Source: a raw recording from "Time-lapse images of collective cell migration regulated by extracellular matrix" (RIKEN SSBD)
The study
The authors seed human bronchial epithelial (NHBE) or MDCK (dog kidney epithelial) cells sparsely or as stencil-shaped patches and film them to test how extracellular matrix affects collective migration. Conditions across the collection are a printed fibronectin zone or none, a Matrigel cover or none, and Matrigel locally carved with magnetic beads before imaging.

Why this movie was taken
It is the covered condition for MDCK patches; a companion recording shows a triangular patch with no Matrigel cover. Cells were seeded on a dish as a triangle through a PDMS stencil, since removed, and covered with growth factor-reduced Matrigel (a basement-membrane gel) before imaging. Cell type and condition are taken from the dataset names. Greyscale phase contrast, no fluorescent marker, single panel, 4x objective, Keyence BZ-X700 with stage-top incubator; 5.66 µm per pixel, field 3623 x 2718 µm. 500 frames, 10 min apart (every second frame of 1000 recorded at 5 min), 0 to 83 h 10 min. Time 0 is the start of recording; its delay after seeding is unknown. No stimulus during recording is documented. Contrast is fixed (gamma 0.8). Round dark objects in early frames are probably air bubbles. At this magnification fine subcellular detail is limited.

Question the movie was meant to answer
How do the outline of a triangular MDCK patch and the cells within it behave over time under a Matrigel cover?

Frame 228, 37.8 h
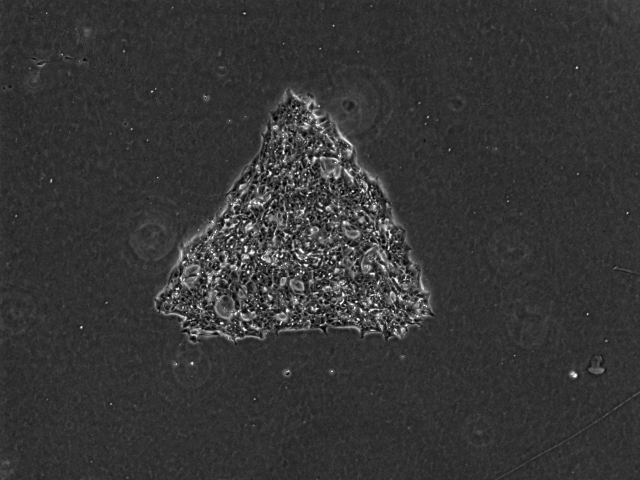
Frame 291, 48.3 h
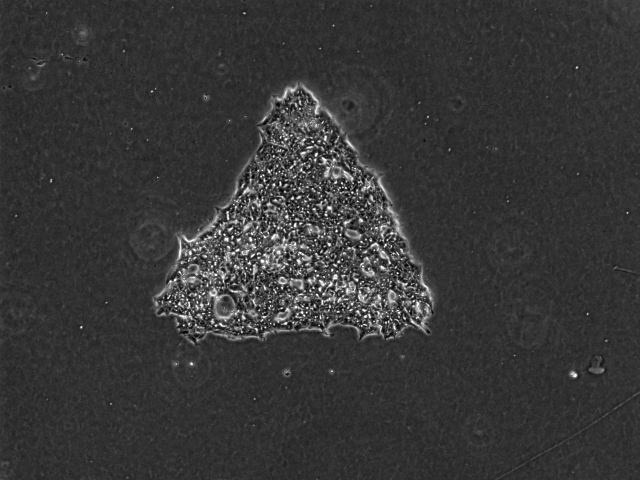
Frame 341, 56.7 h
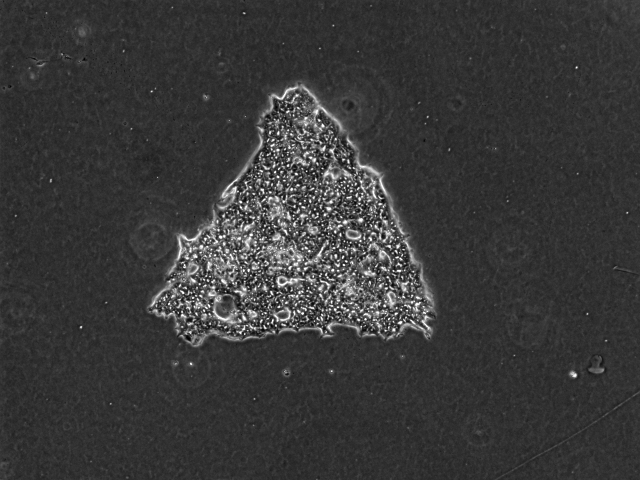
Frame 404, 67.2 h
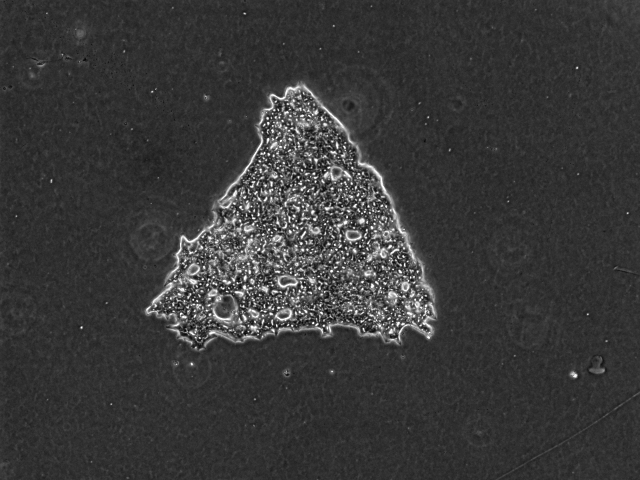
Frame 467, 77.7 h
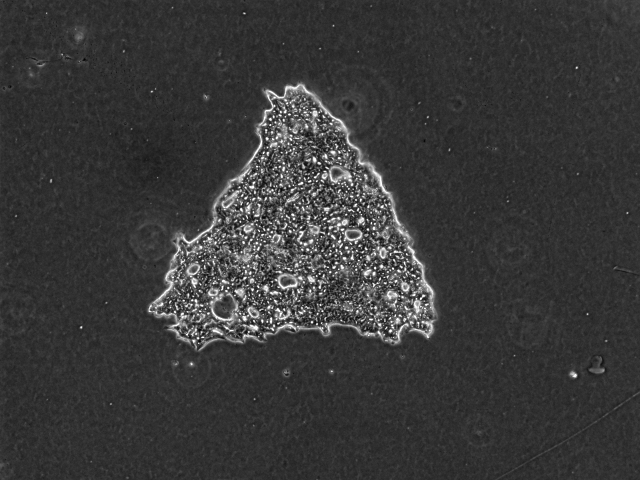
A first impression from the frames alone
Two neighbouring cavities seem to join into one dumbbell, then relax to a bean and later a rounder space. Seen: from about 40 to 48 h a small bright ring lies beside a separate oval space. By about 50 to 57 h they form one outline with a bulb and a narrow tail. By about 62 to 67 h this is a bean-shaped space, and it is rounder still by 83 h. The notes recorded the tail being lost but not a two-cavity origin. Known: MDCK cells in Matrigel can form several lumens that coalesce. Inference: this looks like fusion of two cavities followed by rounding under tension or fluid pressure, which favours closed, fluid-filled spaces over passive unfilled gaps. A chance loss of the cells between two open holes remains possible.

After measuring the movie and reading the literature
One small cavity shrinks beside another that grows
In one gel-covered sheet of kidney cells, two neighbouring cell-free spaces came to share one bottle-shaped outline, but the larger space had nearly closed from view before the smaller ring visibly opened along its remains and grew, so a simple merging of two intact cavities is not shown.

What decides lumen fusion (z-stacks, apical and junction markers, a fluid tracer) is missing here, so the mechanism is untested. What follows is one pair of spaces in one movie.

MDCK cells under basement-membrane gel can leave or build cell-free spaces. The first reader saw two of these join into a dumbbell, then relax to a rounder space, and read that as fusion.

The two spaces and the shared outline are real. A small ring and a larger oval lie side by side from about 28 to 48 h, and by about 49.5 h one bright outline surrounds both. Drift and focus were steady, and single unaveraged frames show the same.

The middle of the story differs. The larger space narrowed from about 40 h: 3355 µm² then, 2283 at 48 h. After the outlines met it went pale and shrank further. At 55-57 h the picture is a round ring with a thin beaded line, while the ring had grown from 879 to 1728 µm². A dark channel through the former septum is found in 0 of 18 frames at 56-59 h and in all 96 frames from 59 to 75 h. A slot thinner than about 3 px would be missed. The resulting bean covers the ring plus the left half of the former right-hand space and grows to 5526 µm², circularity rising from 0.64 to 0.93.

Projected area was therefore not kept: about 3160, then 1730, then 5526 µm². This approaches the reader's own refutation, but height is unknown, so volume is untested.

Later growth is weak evidence for fusion: 4 of 5 unpaired cavities also grew over 56-82 h and 1 shrank; counted from 48 h only 3 of 5 grew, and the tracer jumped on two of them. A shared-looking outline near 26 h separated again, so a joined rim in two-dimensional phase contrast does not prove a joined interior.

The best account, which is inference, is near-closure of one space followed by opening of its neighbour along the remaining seam (about 50%). True lumen fusion keeps about 25%: in marked MDCK cysts one lumen grows while its neighbour shrinks before the junction breaks, over tens of hours. An unresolved thin slot (15%) or a false outline from cells or halo (10%) make up the rest.

The uncovered companion ends at 14.75 h and cannot test the event. The passages read in the source paper treat MDCK only for patch expansion.

This is a single event, partly mis-described, of a known kind.

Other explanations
1) True fusion of two fluid-filled lumens, fluid passing from right space to ring (about 25%). For: ring grows while neighbour shrinks, as before fusion in MDCK cysts; shared outline precedes the visible channel. Against: projected area falls by nearly half first (ring +850 µm², right about -2280 µm², 48 to 56 h); but height is unknown, so volume is untested.
2) Continuous thin slot: the two were joined from 49.5 h as open gaps, the channel merely too thin to resolve until 59 h (about 15%). For: continuous outer outline. Against: 0/18 frames with a channel at 56-59 h; not decisive below 3 px.
3) Overlying or underlying cells, halo or focus giving a false joint outline (about 10%). For: pale grey right lobe at 45-55 h; transient shared-looking outline at about 26 h. Against: steady focus; bean lasts more than 20 h.
Open gap versus closed lumen is a separate question that these data cannot settle; ring interior minimum about 55 late, bare background about 49, is compatible with both.

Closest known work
PMC12238380 (opened), nearest: MDCK cysts form several lumens that fuse over tens of hours by breaking the intervening junctions; one lumen's index rises while its neighbour's falls before fusion, attributed to luminal pressure. Same: cell line, two neighbouring spaces, one grows while the other shrinks, slow end as one. Differs: 3D cysts with E-cadherin/podocalyxin, against a covered flat patch without markers or z. Left as new: only the setting, and the order seen here (near-closure before a visible channel), n=1.
PMC4309897 (opened in passages): closure of gaps by contractile cables and tissue tension in keratinocytes; no joining of two gaps in the passages read. PMC13469578 (opened in passages): model of spontaneous persistent holes in monolayers, citing MDCK on soft gels; no two-hole merging in the passages read. PMC4149355 (not opened; abstract): MDCK sheets under collagen overlay fold from the edge into a lumen; different route. PMC8445475 (not opened; abstract): theory of lumen coarsening by fluid exchange.

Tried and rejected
Minimax septum height: discarded, failed during the joining frames (sentinel 999) and its fixed right seed later lay outside the cavity. Rim traces of the right cavity at about 49-55 h and of the joined shape before 57 h: discarded, overlays miss the visible outline. Cross-section widths at x=294-302 after closure pick up neighbouring cells. Time-averaging as the cause: tested and rejected; single frames give the same outlines and the same channel onset at 59 h. Fusion inferred from later rounding: rejected as non-specific. First crop was on the wrong ring (282,316), later used as control D282. The 5-min frames were not available; 10-min frames used, at reduced pixel size. The channel test cannot resolve slots under about 3 px.

